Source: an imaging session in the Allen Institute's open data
# The rewarded neuron that went quiet

A mouse could earn water by activating one neuron in its motor cortex. Such a neuron usually becomes more active within minutes. This one stayed near its resting rate for about eleven minutes and then lost four fifths of its bursts. The bursts that remained were as large as ever, ten other cells in the same field carried on, and the mouse still took every drop it won.

The earlier minutes give little sign that the mouse had firm control of the cell. It burst about as often between trials as during them, and most often just after the water had arrived, when bursting earned nothing. For a while the mouse won most of its trials anyway. The session shows how far a single spontaneously active neuron can carry an animal, and what happens when that activity runs out.

## The circuit and the task

The cells lie 125 micrometres deep in primary motor cortex, in upper layer 2/3, of a five-month-old male mouse. Excitatory neurons in this layer combine input from sensory cortex, thalamus and one another, and pass it to the deeper neurons that project out of the cortex. Here they made the calcium indicator GCaMP6s. Eleven hand-picked cells were followed at about 19 frames per second. A "burst" below means a calcium transient that stands well clear of the noise and of the signal common to all cells. It probably reflects several spikes, and single spikes would mostly be missed.

One cell, the conditioned neuron, drove a motorised water spout. After a cue, the spout stepped towards the mouth when the cell's fluorescence exceeded a threshold, and stepped faster the brighter the cell became. Nine steps, about 6 millimetres, within ten seconds made water available. The next trial waited until the cell had been quiet for half a second. A few minutes of rest were followed by a main block of 95 trials in 22 minutes, a two-minute pause, and 12 more trials. The mouse won 40 trials in the main block and 4 in the second. A blue light came on after each trial, an addition discussed at the end.

In a study of 78 sessions of this task, Daie and colleagues (bioRxiv, 2026, doi 10.64898/2026.03.03.709199) found that the conditioned neuron's activity rose 2.2-fold on average by trial 40, while most other neurons changed little. They chose neurons that were active but responded little to the cue, and this one was probably picked in the same way. They confined their account of learning to those first 40 trials, and attributed a late fall in success in their example session to disengagement. More than half of the present session lies beyond that point.

## The conditioned neuron lost its bursts, and the other cells did not

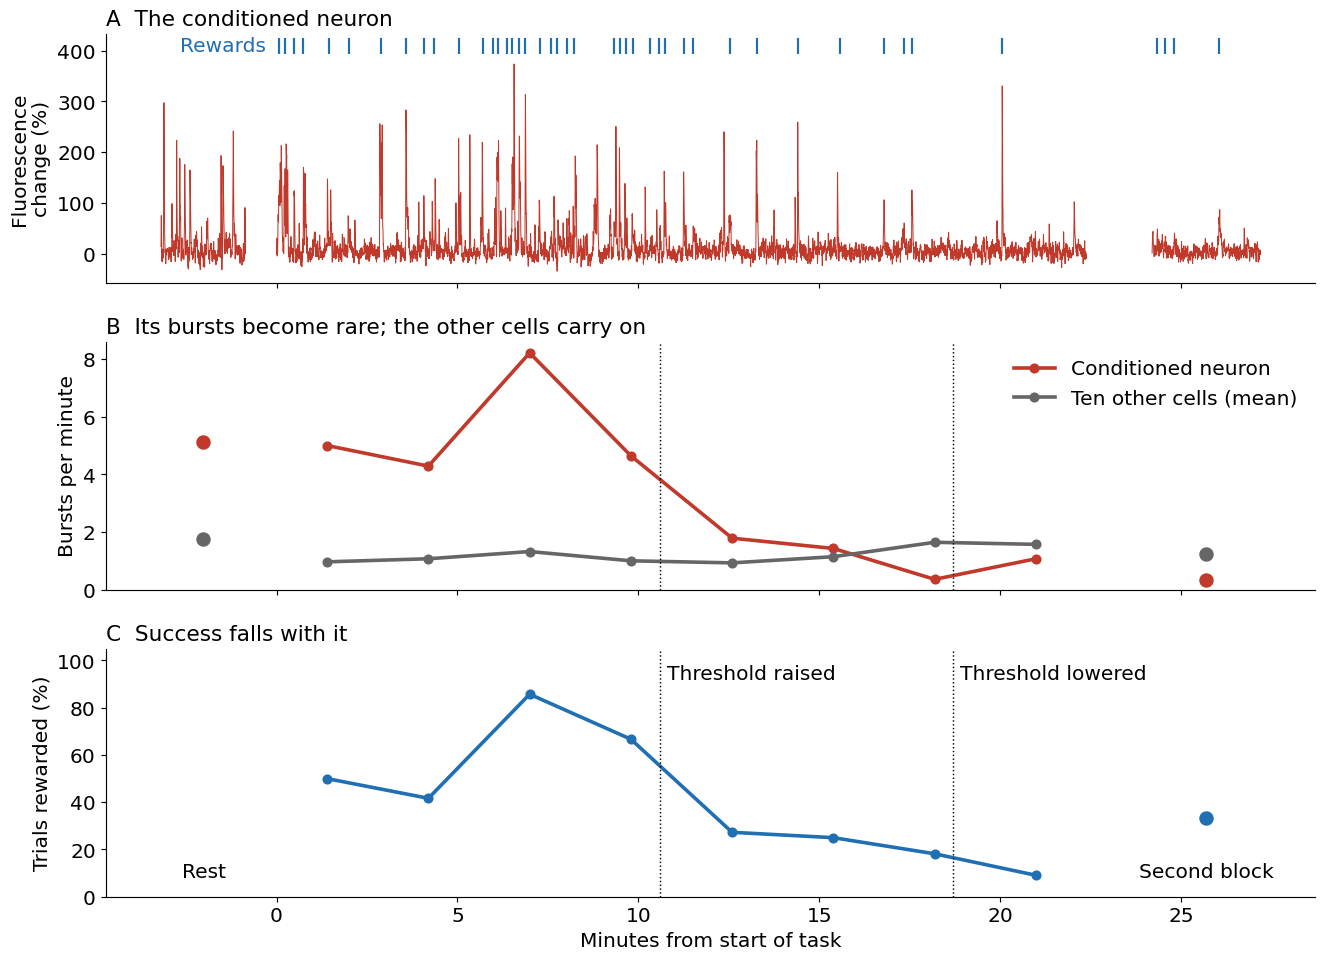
At rest the conditioned neuron was the most active of the eleven, with 4.6 bursts per minute across two rest periods. It made 5.5 per minute in the first half of the main block and 1.2 in the second half, a fall from 62 bursts to 13 (p < 0.001 against shuffled half-minute stretches). The change is best placed at 10.8 minutes, with a plausible range of 9.7 to 12.5. Success fell from 62% of trials to 20%. The pause brought no recovery: the cell burst once in the three minutes of the second block.

The ten other cells together made 122 bursts in the first half and 148 in the second. Activity did shift among them. One fell from 27 bursts to 10, while another rose from 8 to 28. The patch of cortex stayed active, but different cells supplied the activity.

A cell that bleaches or drifts out of focus should give smaller signals, and this one did not. Its median burst raised fluorescence by about 120% in both halves. Its second-largest burst of the block, about 300%, came in the final three minutes. Its resting brightness changed by less than 3%, and the brain shifted by only about a micrometre between halves.

Nor had the mouse stopped wanting water. It collected the reward a median of 0.13 seconds after it became available in the first half, and 0.11 seconds in the second. It licked a median of 18 and 15.5 times in the following four seconds, a difference within chance. It remained ready to drink, although that does not prove it was still making an effort.

The neuron could evidently still fire hard, but was brought to do so less often. My guess is that it lost some input, perhaps one tied to posture or alertness. The mouse had probably not just gone still, since its brain moved no less between rewards than before. Two coincidences leave the trigger open. The small shift of the brain came rather abruptly, about a minute before the fall, as it might if the mouse had resettled. And the threshold was raised slightly at about 10.6 minutes, which could have discouraged the mouse. Lowering it again eight minutes later restored nothing: the mouse won 1 of the last 14 trials of the block.

## Bursts decided the trials but caused only a third of the steps

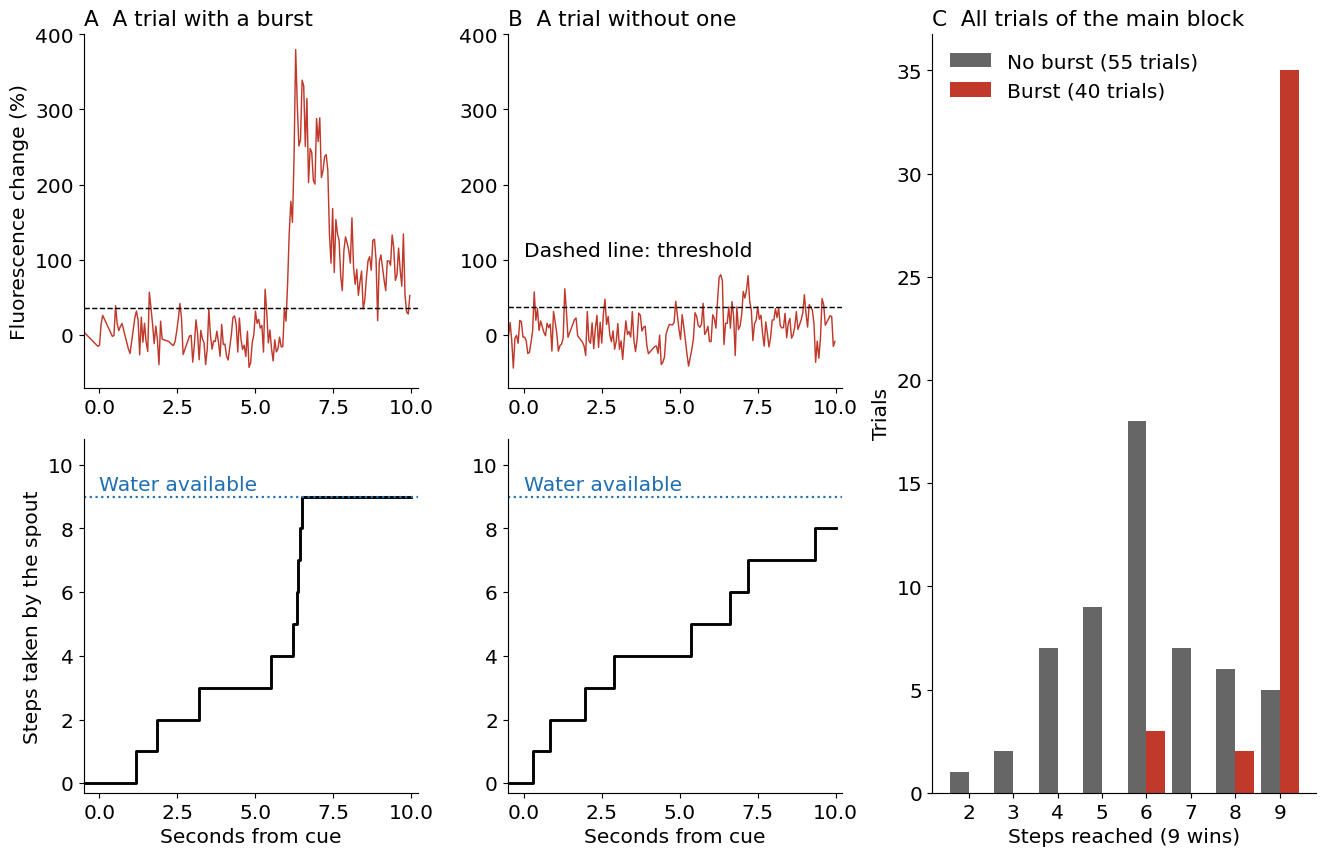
When the neuron was in a burst at some point during a trial, the mouse won 35 times out of 40. Without a burst it won 5 times out of 55. A burst was worth about as much late as early, winning 7 of 9 trials in the second half and 28 of 31 in the first. The shortage of bursts accounts for about three quarters of the fall in success. The raised threshold probably added to it, since trials without a burst averaged 6.6 steps before the change and 5.4 while it lasted.

The spout moved on every trial. The threshold sat about 36% above the cell's resting brightness, and between bursts the signal fluctuated by about 23%, so brief flickers crossed it in roughly one frame in twelve. Of 681 steps, 68% occurred outside any burst. Most of these closely followed a flicker, which could be photon noise, background fluorescence or a spike too small to resolve. A trial with no burst still carried the spout through six of the nine steps on average. The first three rewards of the second block all came without a detected burst, when the cell's baseline was about a tenth brighter than before the pause. The threshold was then raised again.

This matters for learning because the moving spout is the animal's main evidence that it has done something right. Steps outside bursts made up 58% of that evidence in the first half and 81% in the second. As the neuron grew quieter, the feedback said less about it. A plausible consequence, untested here, is a vicious circle in which fewer bursts give poorer feedback, and poorer feedback makes it harder to find whatever produced the bursts.

## The neuron did not save its bursts for the trial

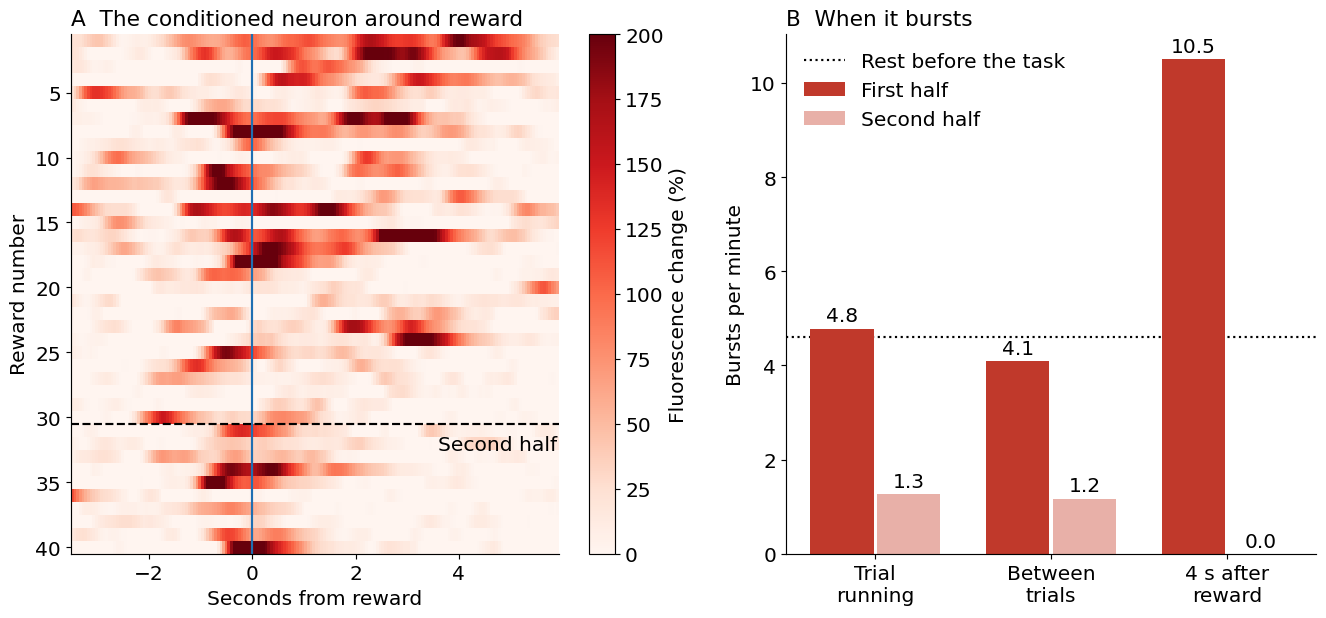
A neuron under purposeful control might be expected to fire when firing pays. Leaving aside the seconds just after reward, this one made 4.8 bursts per minute during trials and 4.1 between them in the first half. Both figures are close to its resting rate of 4.6. In the second half they were 1.3 and 1.2. Across the block there was no detectable preference for the trial (p = 0.78), although with only 54 such bursts a preference of up to twofold could be missed.

The cue had no detectable hold on it. Only 4 of 95 cues were followed by a burst within a second, about what chance would give. Mean fluorescence rose by 6.5%, but trials began only after a quiet moment, and quiet moments elsewhere were followed by a similar rebound of about 4.5%. The cell is of course bright just before most rewards, but that too is built into the task, since its brightness brings the spout.

One observation speaks for some learning. From the first quarter of the block to the second, the period in which learning normally appears, success rose from 11 of 24 trials to 20 of 26 (p = 0.04). The burst rate rose from 3.5 to 6.3 per minute during trials and from 3.0 to 5.3 between them, but with so few bursts both rises are within chance. If the mouse learned something, it may have been a sustained state that made the cell more excitable. The task allowed that strategy, because a burst between trials cost at most a short delay.

## It burst most often after the reward

The one moment the neuron did favour was of no use to the mouse. In the first half it started new bursts at 10.5 per minute during the four seconds after reward, more than twice its rate at other times (p < 0.001 against shifted timing). Such bursts followed 17 of 30 rewards. They began a median of 1.9 seconds after the water, about when the first run of licking typically ended, though they were not locked to the last lick. Daie and colleagues also saw raised activity after reward in mice that were learning, so this timing is not itself a sign of failure.

These bursts were more than echoes of the one that had won the trial. They followed 8 of the 11 early rewards for which no burst had begun in the preceding three seconds. By comparison, only 3 of 15 bursts far from any reward were followed by another within a similar interval.

None of the ten rewards in the second half was followed by a clear new burst, although the mouse drank much as before. Ten rewards are too few to say whether this response faded more than the rest of the cell's activity. They do show that licking alone was not enough to make it fire. My guess is that the neuron was driven by something that often accompanies the end of drinking, such as a movement of the forelimb or face, and that the mouse later stopped doing it. Body movements were not tracked here, so an internal signal related to reward remains possible.

## The whole field brightened around drinking, early and late alike

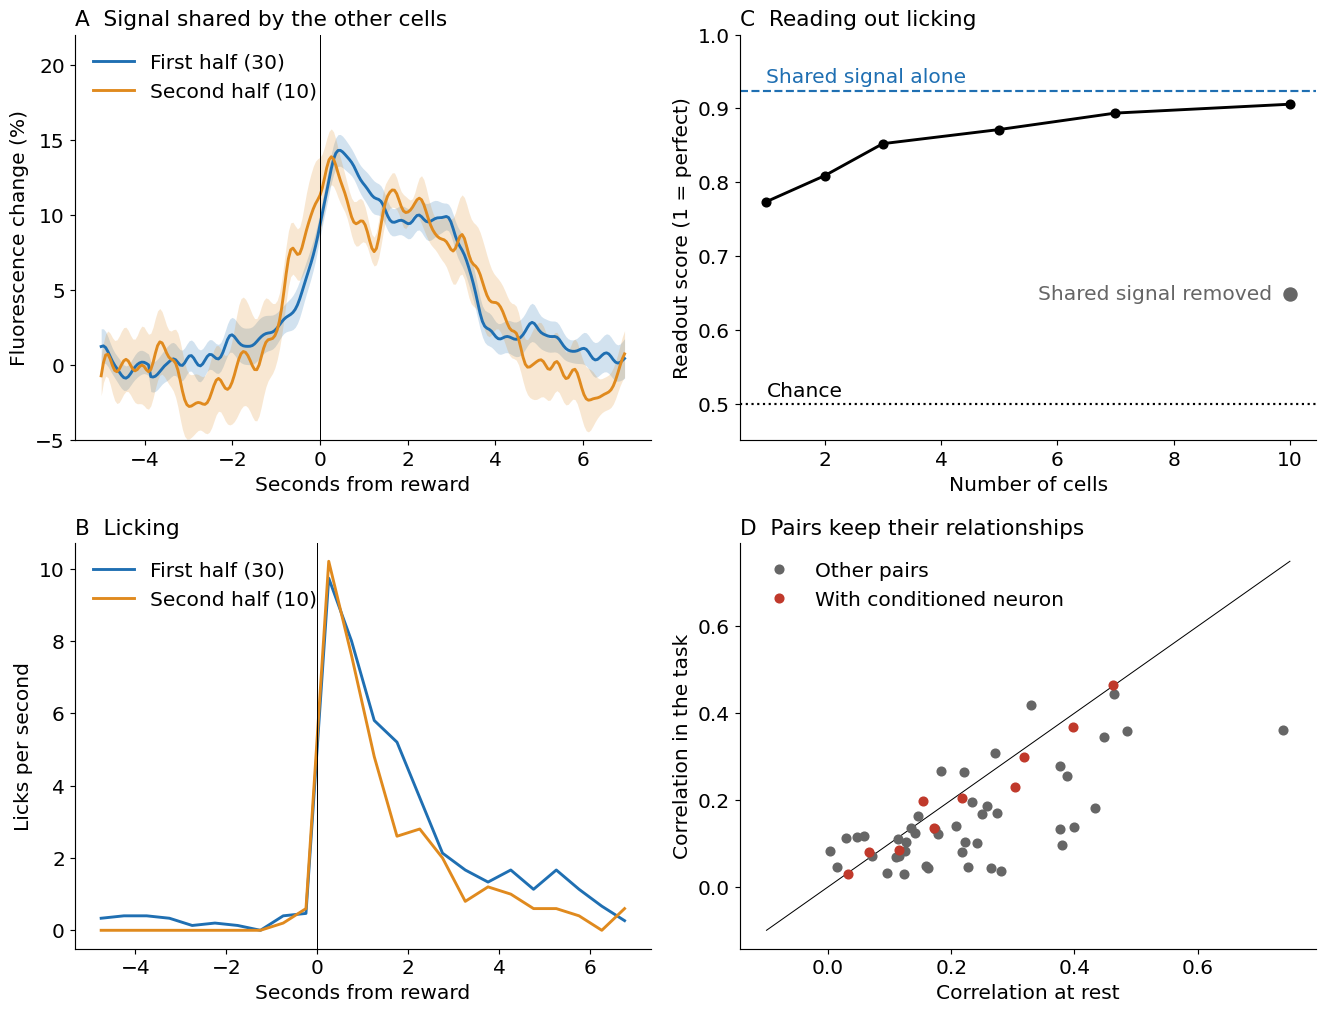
Around every reward the other cells brightened together. This shared signal, the median of the ten, rose on all 40 rewards, by 12% on average over the first two seconds. It began about 0.9 seconds before the water, peaked 0.4 seconds after it, and stayed above half its peak until about 3.4 seconds. It had reached 7% before the tongue touched the spout, so the spout's approach or the preparation to lick probably starts it. It was 12% in the first half and 11% in the second, and so outlasted the conditioned neuron's activity. It also appeared, at 9%, on the 11 rewards with no burst just before the spout arrived. The cue raised it by only 1.4%.

Nine of the ten cells showed a reliable rise, but it would be wrong to call them reward neurons. Each produced a burst of its own around at most a quarter of the rewards, and one never did. A small, smooth rise common to nearly all cells most likely comes from the neuropil, the mesh of axons and dendrites whose light mixes with that of each cell body. Weak firing in many cells could also contribute. On either reading, drinking comes with broad activity in this layer while few of these cells burst strongly.

Licking was accordingly easy to read out. The score used here is the probability of ranking a second of licking above a second without it, in held-out stretches of the session, with 0.5 as chance. One cell gave 0.77 on average, three gave 0.85 and ten gave 0.91. The shared signal alone gave 0.92. With it removed, the ten cells gave only 0.65, slightly above shuffled data. Extra cells thus mainly improved the estimate of one common signal.

The brain also moves during drinking, and its motion alone scored 0.81. Accounting for motion at the same moment reduced the reward signal from 12% to 9%, and including motion in the neighbouring seconds reduced it to 6%. Up to half of the signal thus cannot be told apart from movement, and because motion was sampled only about once a second, faster movement could explain some more.

## The task left the resting relationships in place

Pairs of cells that fluctuated together in the last two minutes or so of rest also did so during the task (panel D above). Across the 55 pairs, the two patterns matched with a correlation of 0.71 (p < 0.001 against shuffled cell identities). The average pair was somewhat less correlated in the task, at 0.16 against 0.23. Much of the match reflects how strongly each cell carries the shared signal. Without that signal the match fell to 0.31, still above chance (p = 0.02).

The conditioned neuron kept its closest partner throughout. Their correlation was 0.46 at rest and 0.49 in each half of the task. The two had independent frame-to-frame noise and often burst separately, so they are unlikely to be one cell seen twice. The partner may have shared part of the decline. Its clear bursts held steady, at 9 and then 10, but with smaller transients included its count fell by about 40%.

Even far from any recorded lick, the conditioned neuron's bursts came with a 5% rise in the shared signal (15 bursts, p = 0.015). The rise at rest was about 3%, too variable to be certain. The bursts may ride on wider events in the circuit, driven by common input that was there before the task began. Nothing in these eleven cells suggests that reward assembled a new group around the conditioned neuron, although so small a sample could easily miss one.

## The blue light had no immediate effect that could be seen

The blue light came on about two seconds after each reward, or as soon as a trial timed out. It lasted 2.4 seconds on average and filled one sixth of the main block. It added about 4% to the fluorescence, switching on and off within a frame or two. That is the signature of stray light reaching the detector, and it has been subtracted from the responses described above.

Failed trials show the light's effect without water. None of the eleven cells responded reliably to its onset or its end, and the shared signal changed by less than 1%. The light also does not explain the conditioned neuron's bursts after reward. Thirteen of those 21 bursts began before it came on, and the cell burst only three times in 134 seconds of light after failed trials.

A slow effect is another matter. The mouse had received two brain injections about five weeks earlier, whose contents are not recorded. In other work, blue light on a similar schedule, one second in five, has been used to activate an inhibitor of CaMKII, an enzyme central to synaptic plasticity (eLife, 2022, 11:e71476). It is only a guess that something of the kind was attempted here, and there were no trials without light for comparison. The session should therefore not be taken as an example of how an untreated cortex fails to learn.

## What this session adds

In this one mouse, a success rate of about 60% needed no more than a neuron bursting near its resting rate and a spout helped along by noise. Eleven minutes in which bursts were regularly followed by water did not secure that activity. It fell away while the mouse's drinking, the field's brightening around it and the pattern of correlations among cells all persisted. Whether the cause was a change of posture, waning effort, the raised threshold or the light cannot be settled here. The observation itself is firm: a layer 2/3 neuron can cut its burst rate nearly fivefold within minutes, with no loss of burst size, even when those bursts are the animal's main route to water.

